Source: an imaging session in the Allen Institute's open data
# Neighbouring VIP interneurons favour the picture that suppresses them least

VIP interneurons in visual cortex are usually described as carriers of the animal's state. They become active when a mouse runs or is aroused, and pictures the mouse knows well turn them down. In this mouse, it mattered a great deal which picture was doing the turning down. Of 81 VIP cells in a patch of primary visual cortex, 70 were most active with the same one of eight photographs. In a neighbouring visual area the favourite shifted smoothly across the cortical surface. Yet the favourite did not excite the population in the usual sense: a blank screen did at least as well.

The state signal held a surprise as well. Activity took seconds to build after the mouse began to run, and the cells were less than half as active in sprints as at moderate speed.

## The circuit and the experiment

VIP cells are inhibitory neurons named for the vasoactive intestinal peptide they make. Other work shows that they inhibit somatostatin interneurons, which inhibit pyramidal cells. Active VIP cells can therefore release the local excitatory network from inhibition. Somatostatin cells inhibit VIP cells in return, and the two types have opposite tastes: VIP cells favour faint stimuli, and somatostatin cells favour strong ones (Millman and colleagues, eLife, 2020).

The recording comes from one seven-month-old male mouse whose VIP cells made the calcium indicator GCaMP6f. A two-photon microscope followed 81 cells in primary visual cortex (V1) and 68 in the lateral visual area (LM), about 11 times a second. The cells lay 75, 150 and 225 µm deep, with six more at 300 µm in LM. Fourteen further outlines were duplicates of cells in another plane and are not counted, and the faintest that remain may be dendrites. Activity is given as ΔF/F, the fractional rise in fluorescence above a cell's quiet baseline.

For an hour the mouse watched a photograph flash for 250 ms every 750 ms, and it earned water by licking when the photograph changed. It had seen these eight pictures in 35 earlier sessions. Two hundred flashes were left out without warning. Five minutes of grey screen came before and after the task, followed by ten showings of a short film. The mouse was free to run. It performed poorly, reporting 62 of 318 changes. It licked on none of 45 sham changes, but cut short 118 other trials by licking too early.

I call the pictures A to H, from most to least VIP activity. In the Allen image set they are numbers 62, 77, 66, 63, 65, 61, 69 and 85.

## Neighbouring cells share a preference

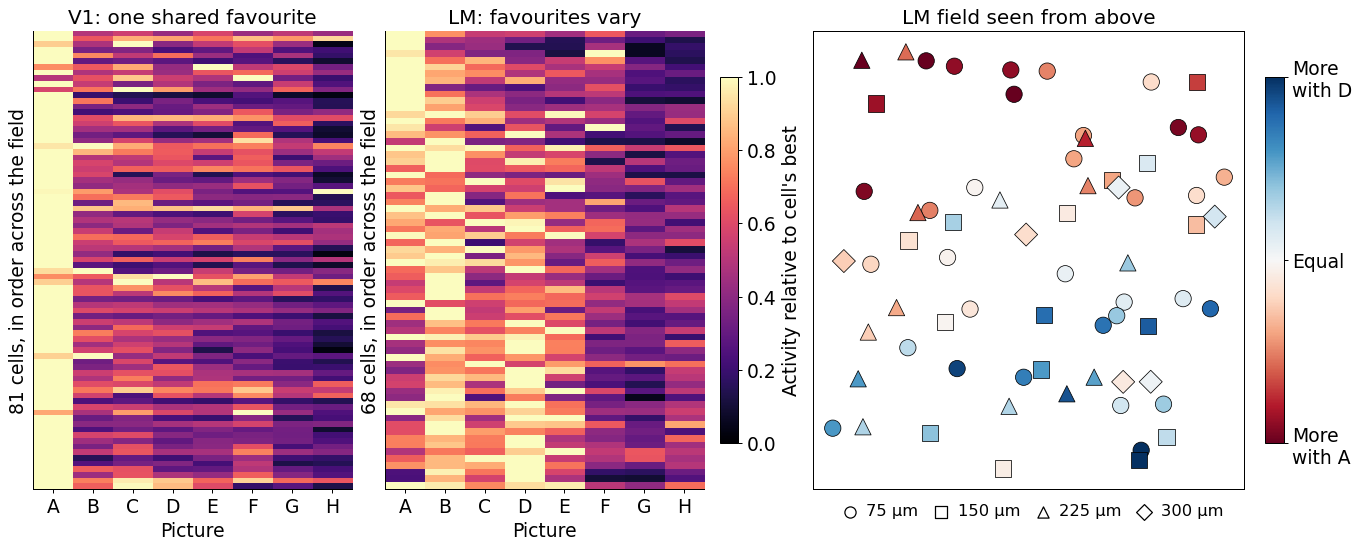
Almost every cell, 140 of 149, changed its activity with the picture being repeated, beyond what shuffled picture labels produced. In V1 the cells nearly all agreed. Picture A was the favourite of 86% of them, at all three depths, though of only about 60% during running. The V1 population averaged 0.45 during A and 0.17 during the other seven. The two areas also agreed on the worst pictures: 128 of the 149 cells were least active with G or H.

In LM the favourite depended on where a cell lay. It moved from A at one edge of the field, through B, to D at the other. Picture D beat picture A in 2 of 23 cells in the first third of the field, 10 of 22 in the middle, and 19 of 23 in the last third. The balance between these two pictures, the pair that stood out, followed position with a rank correlation of 0.80. The same gradient appeared separately at 75, 150 and 225 µm, and in both halves of the hour. Across all eight pictures, position accounted for 29% of the differences in tuning among LM cells and 8% among V1 cells, against about 3% by chance.

Stray light from surrounding fibres carried the same preference, but it does not seem to be the cause. The agreement held in the brightest cells and survived deliberately excessive removal of the background. Arousal does not explain it either. In the resting mouse with a small pupil, V1 cells averaged 0.29 during A and 0.06 otherwise. With a large pupil the values were 0.34 and 0.08.

The likely explanation is that each VIP cell reflects the pooled activity of the cortex around it. Neighbours look at the same part of the picture and so receive the same verdict. LM packs visual space into less tissue than V1, so a field of view there should span more of the scene, and a gradient would follow. Receptive fields were not mapped here, so this is an inference.

## The favourite picture suppresses least

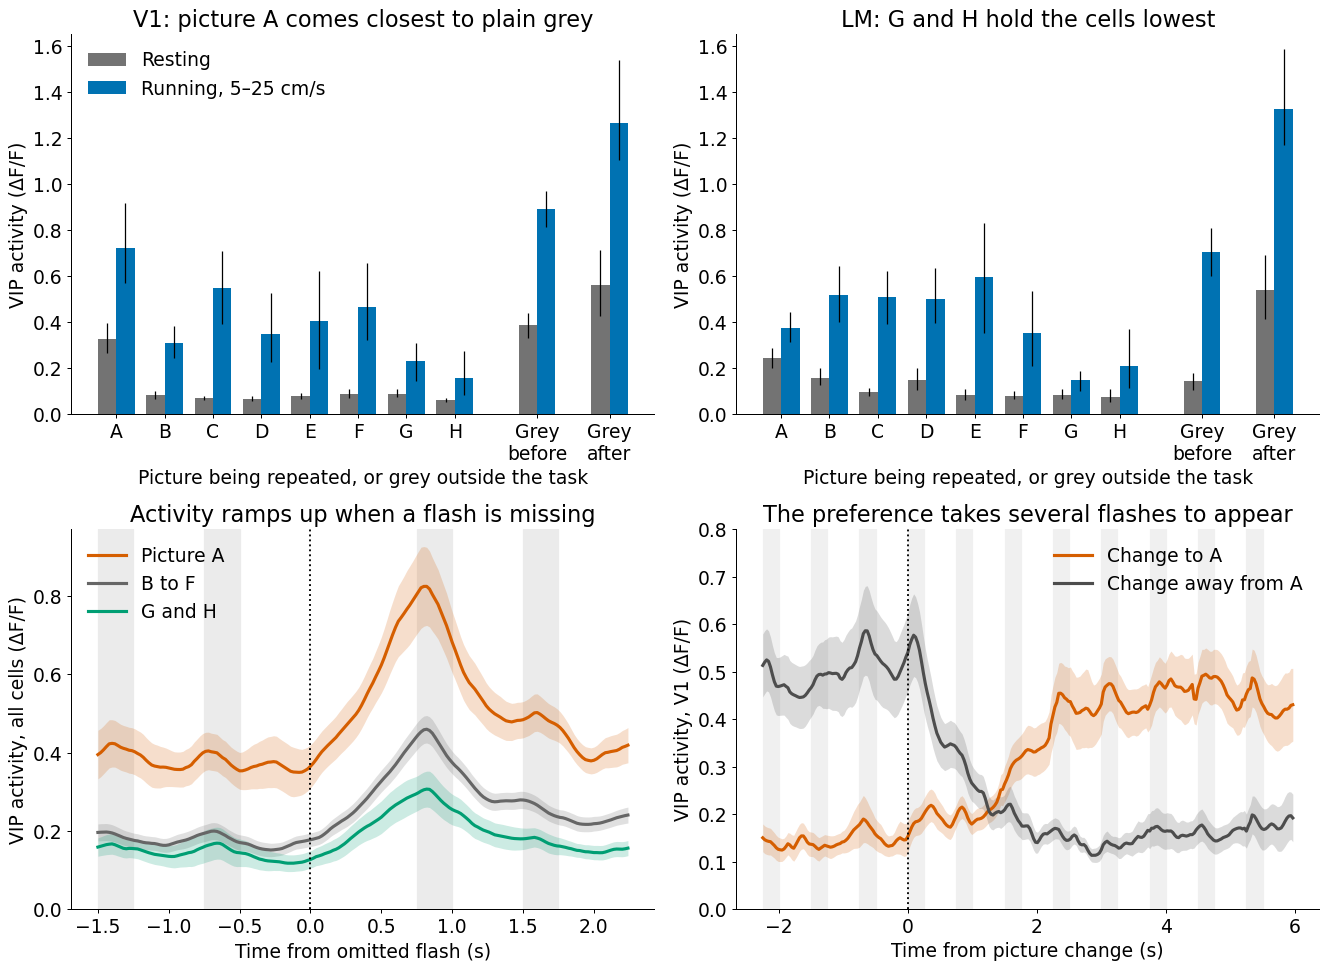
No picture raised the V1 population above its level on a plain grey screen (upper panels, with 95% intervals). At rest, V1 cells averaged 0.39 on grey before the task and 0.56 after it, 0.33 during A, and only 0.06 to 0.09 during each of the other pictures. During moderate running they averaged 0.89 and 1.26 on grey, 0.72 during A and 0.16 during H. In the running mouse, LM cells ranged from 0.70 and 1.33 on grey down to 0.14 during G.

Grey was not a fixed reference. Once the mouse had settled after the task, the V1 level fell to 0.35, so A was not clearly below it. In LM, the brief resting sample before the task fell below the level during A.

A picture could outweigh locomotion. V1 cells were about twice as active when the mouse sat still in front of A as when it ran in front of H. Running also uncovered differences among the other seven pictures, which at rest all held the V1 cells near their floor.

The timing points to suppression too. Population activity rose late in each grey gap, peaked about 50 ms after the next flash began, and then fell. Averaged over pictures, a flash lowered activity in 89 cells and raised it in five. Even during A, the V1 cells rose before each flash and declined after it.

The simplest mechanism is that each flash drives local pyramidal cells, which recruit somatostatin cells, which inhibit the VIP cells. Picture A may offer little contrast to this patch of V1. Neither the pictures' contents nor somatostatin activity could be examined, so this is a guess. Suppression may not be the whole account either: during running, about a third of the cells were more active with their best picture than on grey.

## A missing flash lets the cells recover

When a flash was omitted, 142 of 149 cells ramped upward until the next one arrived. The population rose by 0.25 on average, about equally in V1 and LM, and peaked 0.8 s after the missing flash was due. This ramp is well known for familiar pictures (Garrett and colleagues, eLife, 2020).

Here its size depended on which picture was missing (lower left panel above). The rise was 0.41 within a run of A, 0.25 within B to F, and 0.17 within G or H. The difference between the extremes held when the mouse was still. The ramp also depended on state, reaching 0.50 during moderate running, 0.21 at rest and 0.14 around licking. The omissions themselves did not change running speed as the ramp grew.

These ramps could be recovery from an inhibition that outlasts each flash and lingers longer after a stronger picture. But activity roughly doubled in all three groups of pictures, so a single signal of expectation, scaled by how excitable the cells already were, would fit too. Because the flash rhythm never varied, this session cannot separate the two.

When the task ended, with the mouse still, activity climbed from 0.03 to about 2 within four seconds of the last flash, far beyond an ordinary omission. It was still 0.30 some four minutes later. This happened only once, and the pupil widened during the surge, so arousal probably contributed.

## Repetition strengthens the preference

Most visual responses are largest when a stimulus first appears and then adapt. With their favourite, the V1 VIP cells did the reverse (lower right panel above). After a change to A, their activity on the first five flashes was 0.20, 0.22, 0.35, 0.43 and 0.44. Later flashes beat the first two in 35 of 40 such changes, while running speed stayed roughly level.

Accumulating calcium is unlikely to be the whole cause. The inferred rate of new calcium events also rose about threefold. And suppression returned quickly: when another picture replaced A, the event rate fell by about 60% on the first flash and 90% on the second.

The cells are therefore quick to be silenced and take two to three seconds to come back. Perhaps any new picture, even a weak one, briefly drives the inhibitory pathway hard, and VIP cells escape only as that drive adapts. Inhibition left over from the previous picture could add to the delay.

Over the hour, much less changed. The mouse ran for 64% of the first quarter and 21% of the last. Its success fell from 30% in the first half hour to 10% in the second. Yet the omission ramp measured 0.29, 0.19, 0.26 and 0.26 in the four quarters, and A was the favourite of 62 V1 cells in each half taken alone. These signals outlasted the mouse's interest in the task.

## The cells lag running and favour moderate speeds

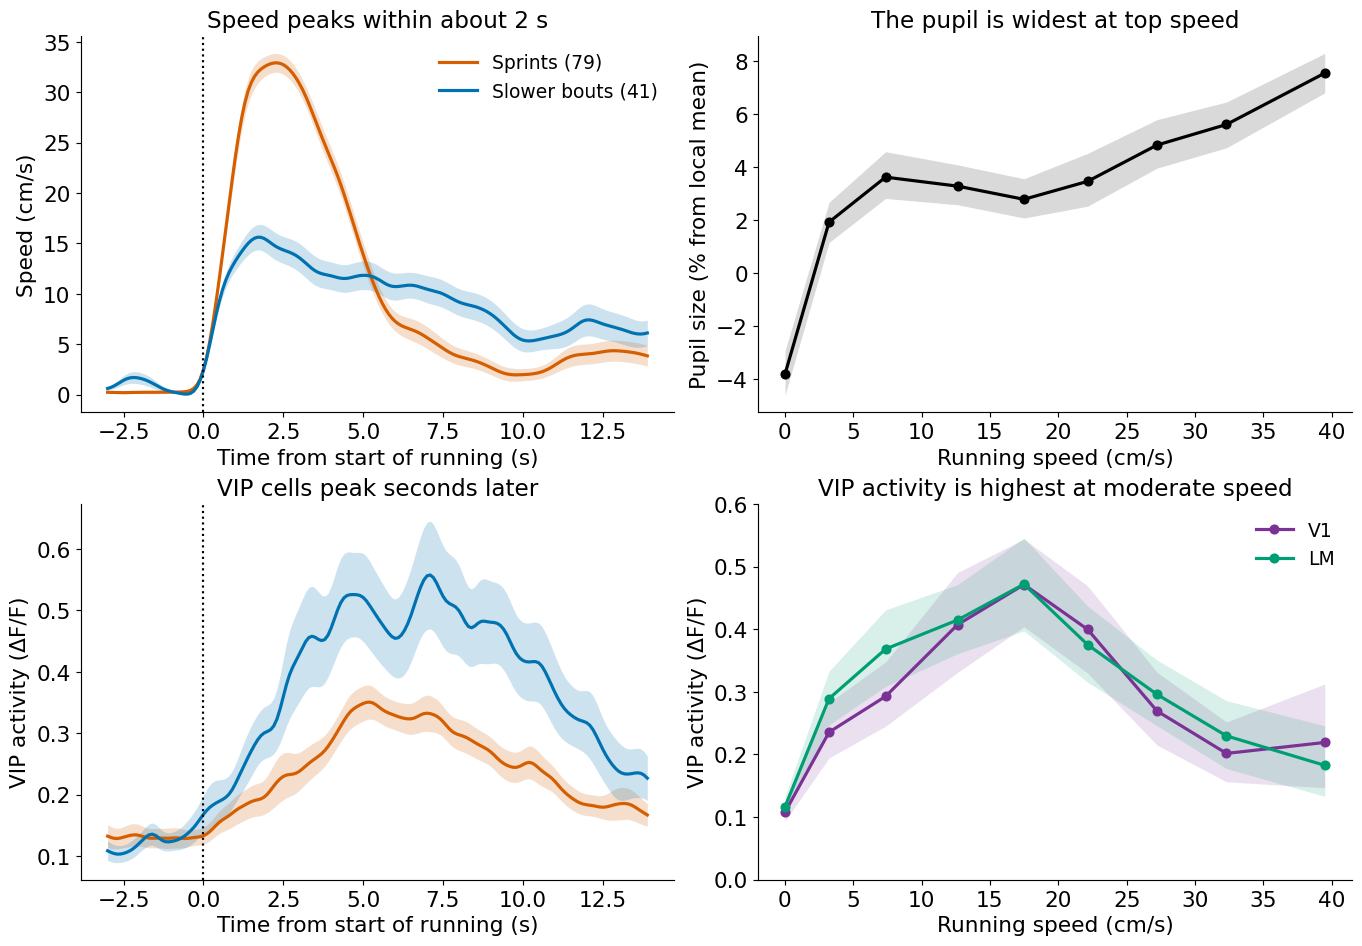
Moderate running raised activity in 138 of 149 cells, as expected from earlier work (for example Dipoppa and colleagues, Neuron, 2018). But the rise was slow. Over 120 starts, the pupil reached half its dilation at 0.4 s and running reached half its peak speed at 0.7 s. VIP activity began to climb within the first second, but reached half its peak only at 2.5 s and was highest after 5 to 7 s. The indicator is not that slow, since the same cells traced an omission ramp in under a second.

This mouse often ran in sprints, especially late in the session, that lasted about six seconds and peaked near 38 cm/s. The VIP population averaged 0.11 at rest, 0.45 at 10 to 20 cm/s, and only 0.21 above 30 cm/s. Of the 149 cells, 128 were reliably less active at the high speed than at the moderate one, and none showed the reverse. V1 and LM traced nearly the same curve. The pupil, meanwhile, was widest at top speed.

The two effects are entangled. The fastest running came early in a bout, and activity took about 3.5 s to reach half its peak in sprints, against about 2 s in slower bouts. But with time into the bout, picture and time in the session all allowed for, activity in sprints was still lower by 0.22 (95% interval 0.08 to 0.34). The drop also appeared in inferred calcium events and, in briefer samples, on grey and during the film. Omission ramps shrank to 0.20 in the 12 cases that fell during fast running.

These VIP cells thus reported neither speed nor pupil-linked arousal in a simple way. Acetylcholine from the basal forebrain is thought to excite VIP cells during locomotion, and a slowly building drive of that kind could explain the lag. My guess is that a brief sprint is a different behavioural state from steady running and recruits that drive less. Movement of the brain out of focus during sprints cannot be wholly excluded.

## The mouse reported the pictures that silenced the cells

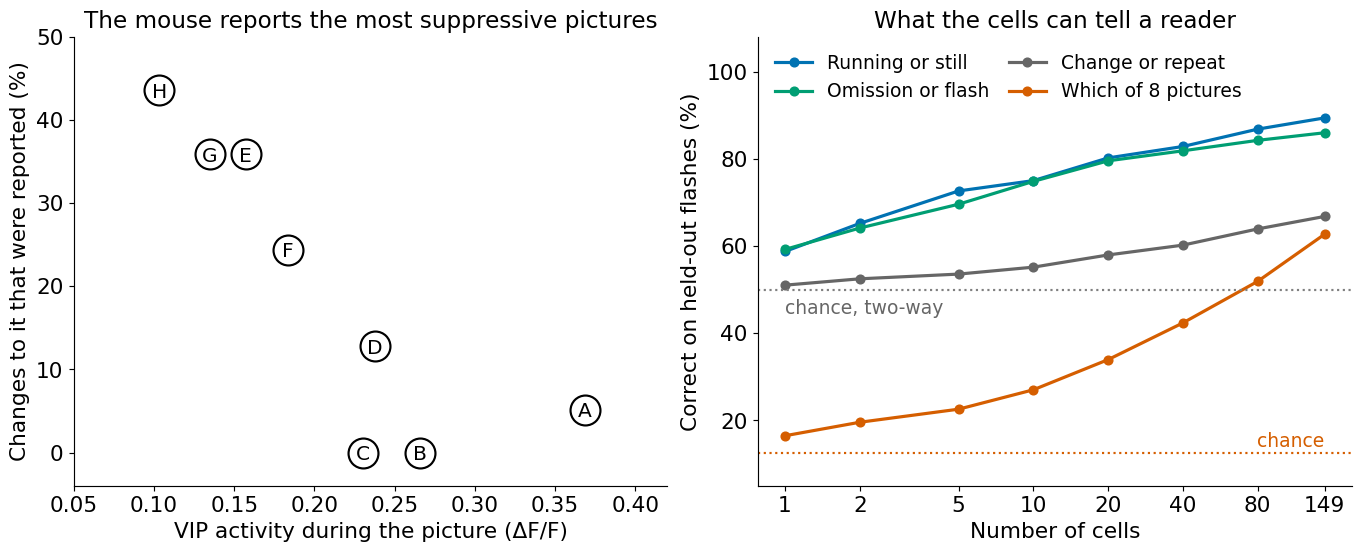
The mouse's successes were very uneven (left panel). It reported 31 of 78 changes to G or H, but only 2 of 121 changes to A, B or C. Across the eight pictures, less VIP activity went with more reports, with a rank correlation of −0.86. That figure uses VIP activity only from stretches that followed a missed change and held no licking, so drinking does not create it. It weakened to between −0.6 and −0.8 for rest or running alone, where chance is hard to exclude with eight pictures.

Nothing here suggests that the VIP level caused the decision. Activity just before a change was the same for hits and misses, 0.25 against 0.24, and the two had not clearly separated when the mouse typically licked, 0.56 s later. Perhaps a picture that drives cortex strongly both suppresses VIP cells and tempts a poorly motivated mouse to lick. The most reported pictures also drew more premature licks when they merely repeated.

Reward brought no burst of activity. After a hit the population fell from 0.25 to 0.10. Around water delivery, 116 cells decreased and two increased. During early learning of an auditory task, by contrast, reward activates most VIP cells across the cortex (Szadai and colleagues, eLife, 2022). The fall here need not be a reward signal, because the mouse stopped to drink and usually faced a suppressive picture. Missed changes to the three most often reported pictures also lowered activity, from 0.23 to 0.16.

## Deeper cells follow the film more closely

The cells were not all alike. Activity that repeated reliably from one showing of the film to the next appeared in 71 of 83 cells at 150 µm or below, against 29 of 66 at 75 µm. The typical cell at 75 µm kept only 35% of its preceding grey-screen activity during the film, while the typical cell at 225 µm kept 84%. This trend appeared in both V1 and LM, and it remained when only moderate running was compared.

About one cell in eight gave a brief extra response to a changed picture. These were roughly twice as common at 225 µm or deeper, but too few to be sure of the difference.

The shallowest VIP cells seem to meet vision mainly as inhibition, whereas deeper ones may also receive more excitation from visually driven neighbours. Different VIP subtypes at different depths could produce this, but subtypes were not identified. Each depth was sampled by just one plane per area.

## A few cells report state, and many are needed for the picture

The right panel of the last figure shows how well a simple linear reader could use the cells on flashes it had not been trained on. Twenty randomly chosen cells told running from stillness 80% of the time, and an omission from a flash equally well. All 149 raised those scores only to 89% and 86%, as expected if the cells largely repeat one message. Telling a change from a repeat reached just 67%.

Naming the picture took more cells, and kept improving. Against a chance level of 12.5%, ten cells scored 27%, forty scored 42%, and all of them scored 63%. Running, pupil and gaze alone gave 15%. The score was 79% while the mouse ran and 54% while it was still, which fits the idea that suppression can only carry information when there is activity to suppress. A reader trained on later repeats scored 63% on a picture's fifth flash but 16% on its first, when lingering calcium probably misled it: half the time it named the previous picture.

Only one of the 149 cells showed no reliable relation to flashes, omissions, pictures, changes or the film. Cells that never became active would have been hard to find, however, so the true silent fraction may be larger.

## What this suggests about the circuit

In this one mouse, VIP activity reflected a slow drive linked to locomotion, set against a fast suppression that depended on the picture and on the cell's place in the cortex. If these cells disinhibit their neighbours as they do in other experiments, the release would be uneven. It would gather over a few seconds in patches of cortex where the scene is weak and unchanging, and it would be withdrawn within a flash or two when something strong arrived. That would make VIP cells part of a local gain control. Testing the idea would take recordings of somatostatin and pyramidal cells in the same patch, with the local contrast of each picture known.

